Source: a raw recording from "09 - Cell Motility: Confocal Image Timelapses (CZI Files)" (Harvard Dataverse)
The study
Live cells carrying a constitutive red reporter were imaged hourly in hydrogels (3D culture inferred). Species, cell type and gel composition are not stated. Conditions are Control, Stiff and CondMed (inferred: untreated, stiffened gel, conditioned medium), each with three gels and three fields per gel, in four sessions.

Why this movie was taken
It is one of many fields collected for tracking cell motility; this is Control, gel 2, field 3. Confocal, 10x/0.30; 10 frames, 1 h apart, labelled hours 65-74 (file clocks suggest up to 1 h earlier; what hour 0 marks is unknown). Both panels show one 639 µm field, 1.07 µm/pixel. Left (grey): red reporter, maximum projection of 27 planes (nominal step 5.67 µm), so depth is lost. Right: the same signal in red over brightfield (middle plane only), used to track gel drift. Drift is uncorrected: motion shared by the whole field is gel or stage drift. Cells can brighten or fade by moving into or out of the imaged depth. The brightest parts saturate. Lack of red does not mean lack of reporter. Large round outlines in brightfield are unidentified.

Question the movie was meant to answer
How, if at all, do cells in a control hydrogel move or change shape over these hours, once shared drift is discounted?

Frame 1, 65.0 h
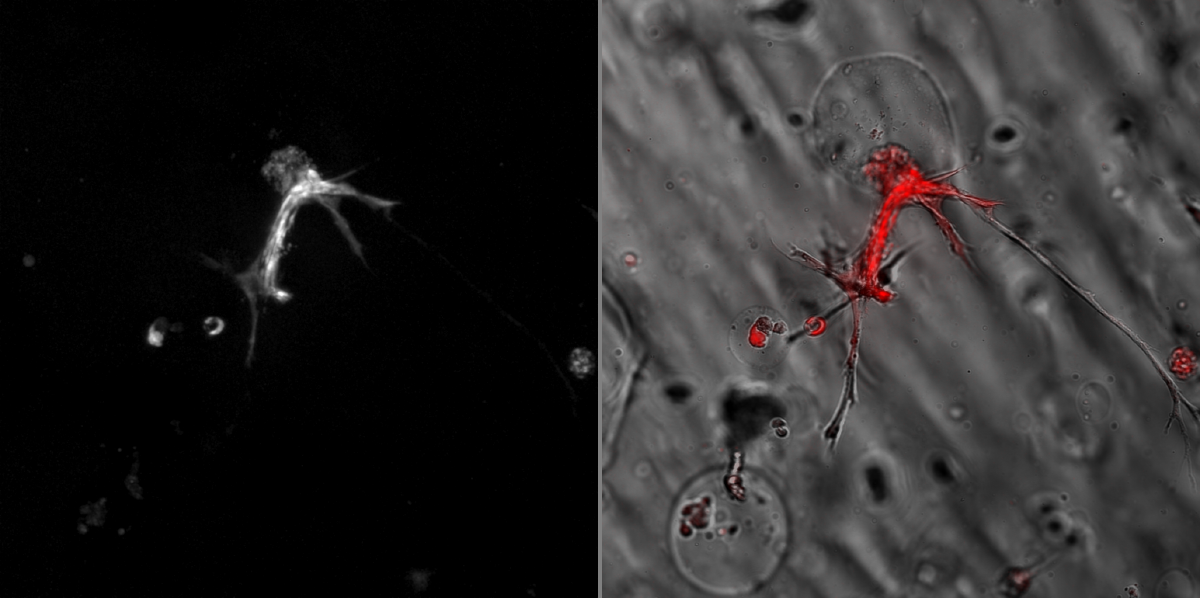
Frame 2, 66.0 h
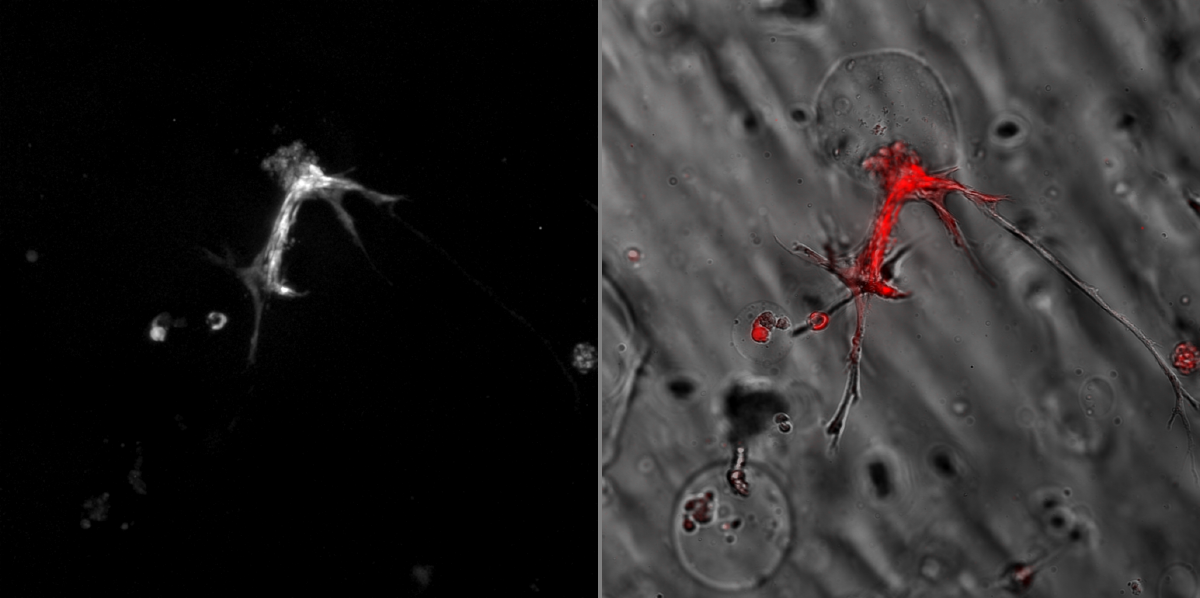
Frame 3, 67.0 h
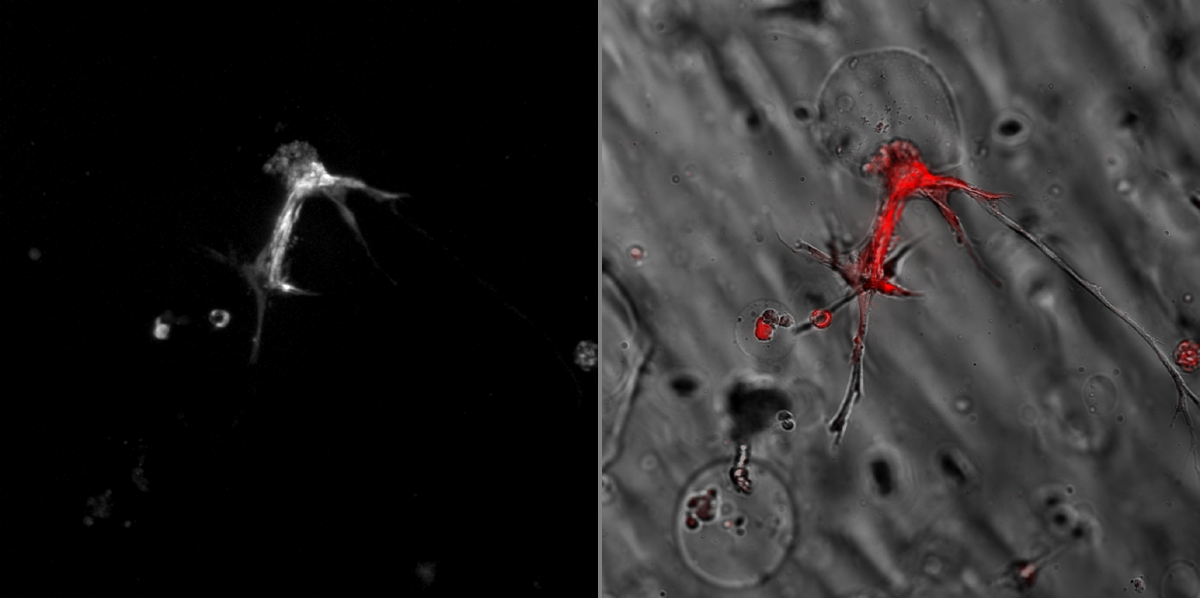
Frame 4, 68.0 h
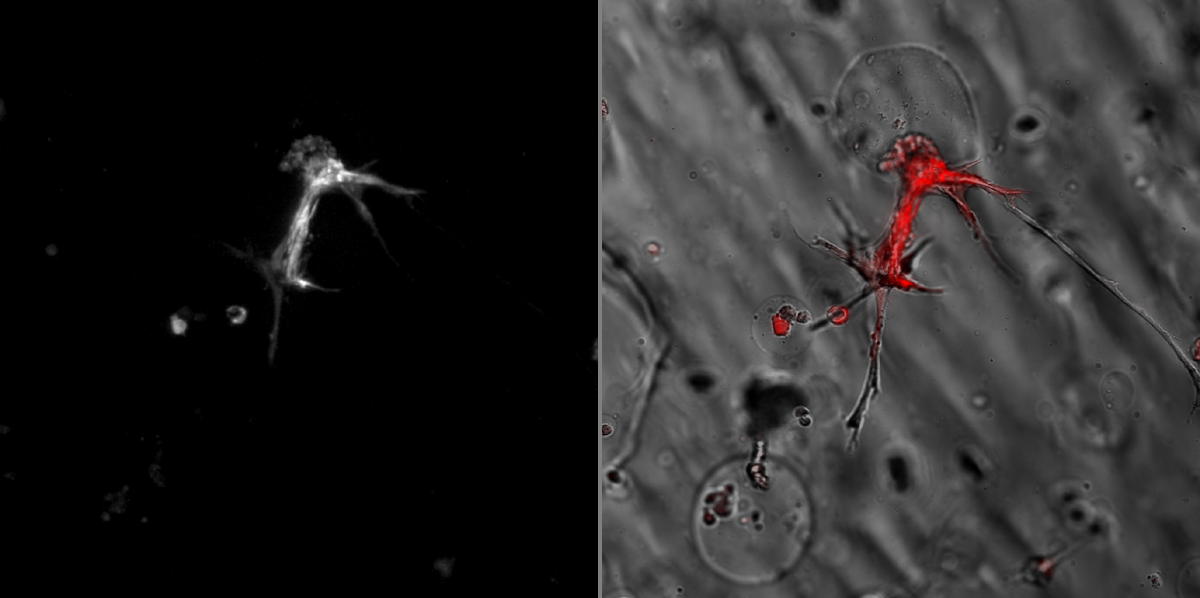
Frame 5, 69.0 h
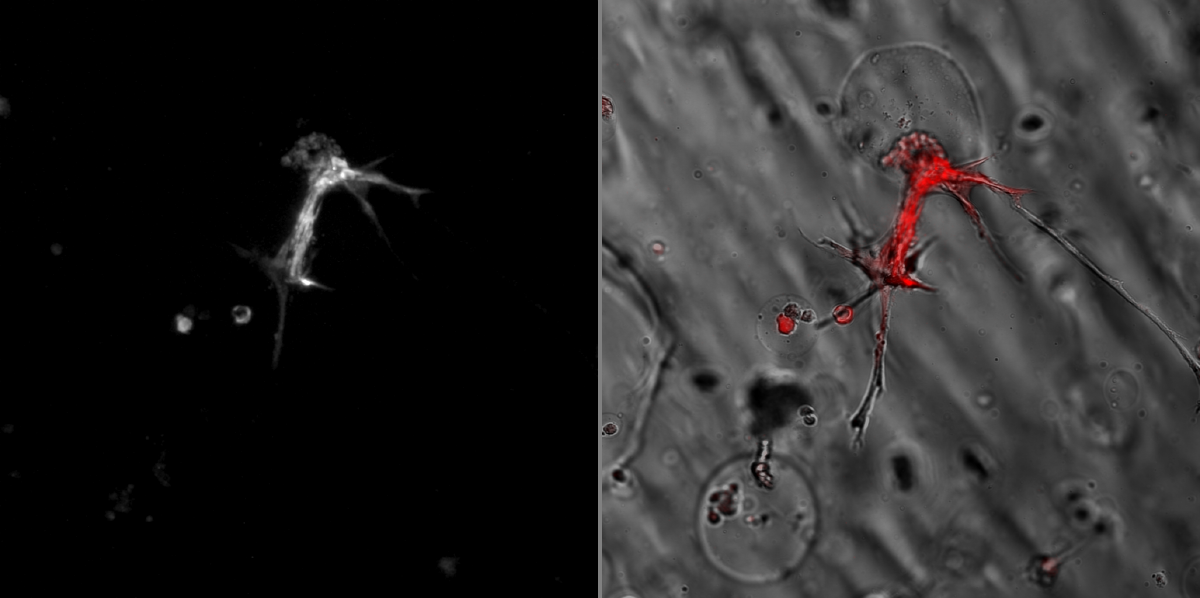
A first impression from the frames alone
Cell contents appear to shift from one established arm to another while the trunk stays still. Seen: the outer half of the middle upper arm loses about four fifths of its reporter relative to the compact bodies. Over the same nine hours the reporter front in the descending arm moves almost 40 µm along a process that brightfield shows from the start, about 4 µm per hour. The front kept advancing while the image dimmed to 70 h, so a brightness change alone cannot explain it. Known: a freely diffusing protein would fill a connected process this short much faster, so a front lasting hours suggests restricted entry, slow bulk movement or gradual widening of a thin process. Inference: the cell may be reallocating cytoplasm between arms without moving its body, a form of polarity change that centroid tracking would miss. The two changes may also be independent.

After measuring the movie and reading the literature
One cell arm shrinks while another arm lengthens
In one branched red cell mass followed for nine hours in a gel, one arm lost most of its red signal early while red signal crept about 37 micrometres along another process already visible in brightfield, but nothing measured links the two changes, so a transfer of contents between arms is not shown.

What could not be tested comes first. Only projections are available, and there is no membrane marker or photobleaching, so neither the cause nor the number of cells involved can be settled. Everything below concerns one cell mass in one movie.

Its trunk stays in place: brightfield and red agree on drift to about half a pixel. Red in the descending arm advances about 37 µm in nine hours, forward in nine of nine steps by one relative threshold, in eight of nine by a half-plateau measure, and less steadily by a third. Fixed thresholds fail, because brightness dips and recovers across the session; five of five other movies show the dip. The advance continued during dimming, and two control arms stayed within 6 µm through the same dip, so the dip alone does not explain it.

The middle upper arm loses about 85% of its outer signal. The bulge moves inward, the inner segment briefly gains and a thin tail is left, which looks like retraction.

Transfer between them is not supported. Most of the loss falls in the first hour, when the other arm gains almost nothing. Step changes correlate at +0.25, but nine steps leave a wide chance range (-0.74 to +0.41), so transfer is not excluded. Other arms change as well, so the pair was chosen from several. No linked shift was shown in the five other movies; one has a finger extending 26 µm beside an existing process, with an unreliable opposite finger.

The nature of the descending process is inferred. Red ends in a tip that splays at 74 h at a brightfield junction, and cells without visible red appear in three of six fields. I therefore favour, at about 40%, growth along a dim neighbour. The brightfield evidence against widening is weak, since the test missed one of two clear positive controls. Projection and focus drift could contribute: in a conditioned-medium movie red vanished while brightfield stayed sharp, and axial drift was not measurable here. The forked tip and its late advance, after lateral drift nearly ended, argue against this.

The record says nothing on protrusions and the source paper was not found. The nearest opened paper, PMC2764386, describes non-migrating fibroblasts that continually withdraw and extend arms in 3D collagen. PMC6089916 measures unequal mass between leading and retracting protrusions, and PMC6342997 shows cells using other cells' processes as tracks. Two real but ordinary shape changes remain; their link is unproven.

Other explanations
1. Contents reallocated from the middle to the descending arm, 0 of 5 other movies: for, amounts are of the same order (about 3000 lost, 2300 gained), though a maximum projection does not conserve amount; against, no matching timing (weak test). About 8%.
2. Slow filling or widening of one continuous process of the same cell: for, one process looks continuous in brightfield and the front lasts nine hours; against, steady rim width (weak), forked tip, junction. About 15%, little changed by the evidence.
3. Projection, tilt or focus drift: could have produced part of either change. In CondMed Gel1 Image3 red disappears while brightfield stays sharp, so sharp brightfield does not prove being in depth; one z shift with arms tilted oppositely could yield both changes. Against: compact forked tip, the tip advances most after lateral drift had nearly ended, middle arm's far tail still visible. Axial drift itself was not measurable. About 12%.
4. Brightness or black-level change: not sole cause, since the tip advances during dimming and two control arms stay within 6 µm; late amplitudes remain unreliable. Under 5%.
5. Entry into an empty matrix tunnel: possible; against, the far end changes shape like a living tip. About 8%.

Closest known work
Nearest: PMC2764386 (opened). Fibroblasts in 3D collagen continuously retract protrusions and form new ones 'on the spot'; 0 of 8 cells followed for 16 h migrated. Same: arms change while the body stays. Differs: ocular fibroblasts, collagen, 15-20 min sampling, no reporter front. What is left as new: only the pace and tip of red along a pre-existing process in one cell mass.
PMC6089916 (opened): mass maps of mesenchymal fibrosarcoma cells in 3D collagen; leading protrusions 0.55, side 0.38, retracting 0.32 pg/µm². Same: arms differ in content with polarity. Differs: migrating cells, dry mass, no slow front.
PMC6342997 (opened): cancer cells migrate on fibroblast protrusions in 3D collagen. Same: another cell's process as a track. Differs: two cell types, whole cells move quickly.
PMC9980292 (opened): another group's lung hydrogel; not the source. PMC6158345 and PMC10980809: search results only, not opened.

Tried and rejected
Fixed or body-scaled intensity thresholds for the front: follow the brightness dip. Sharp brightfield as proof of depth: fails in CondMed Gel1 Image3. Faint red beyond the front in frame 1 as proof of depth: bulb 0.355, background 99th percentile 0.372. Timing correlation as a disproof of transfer: underpowered. Brightfield constancy as a disproof of widening: misses one of two clear positive controls. Stiff Gel1 Image2 apparent advance 64 to 103 µm: very gradual edge and path ran out. Plane-by-plane and summed-stack tests: impossible with projections.

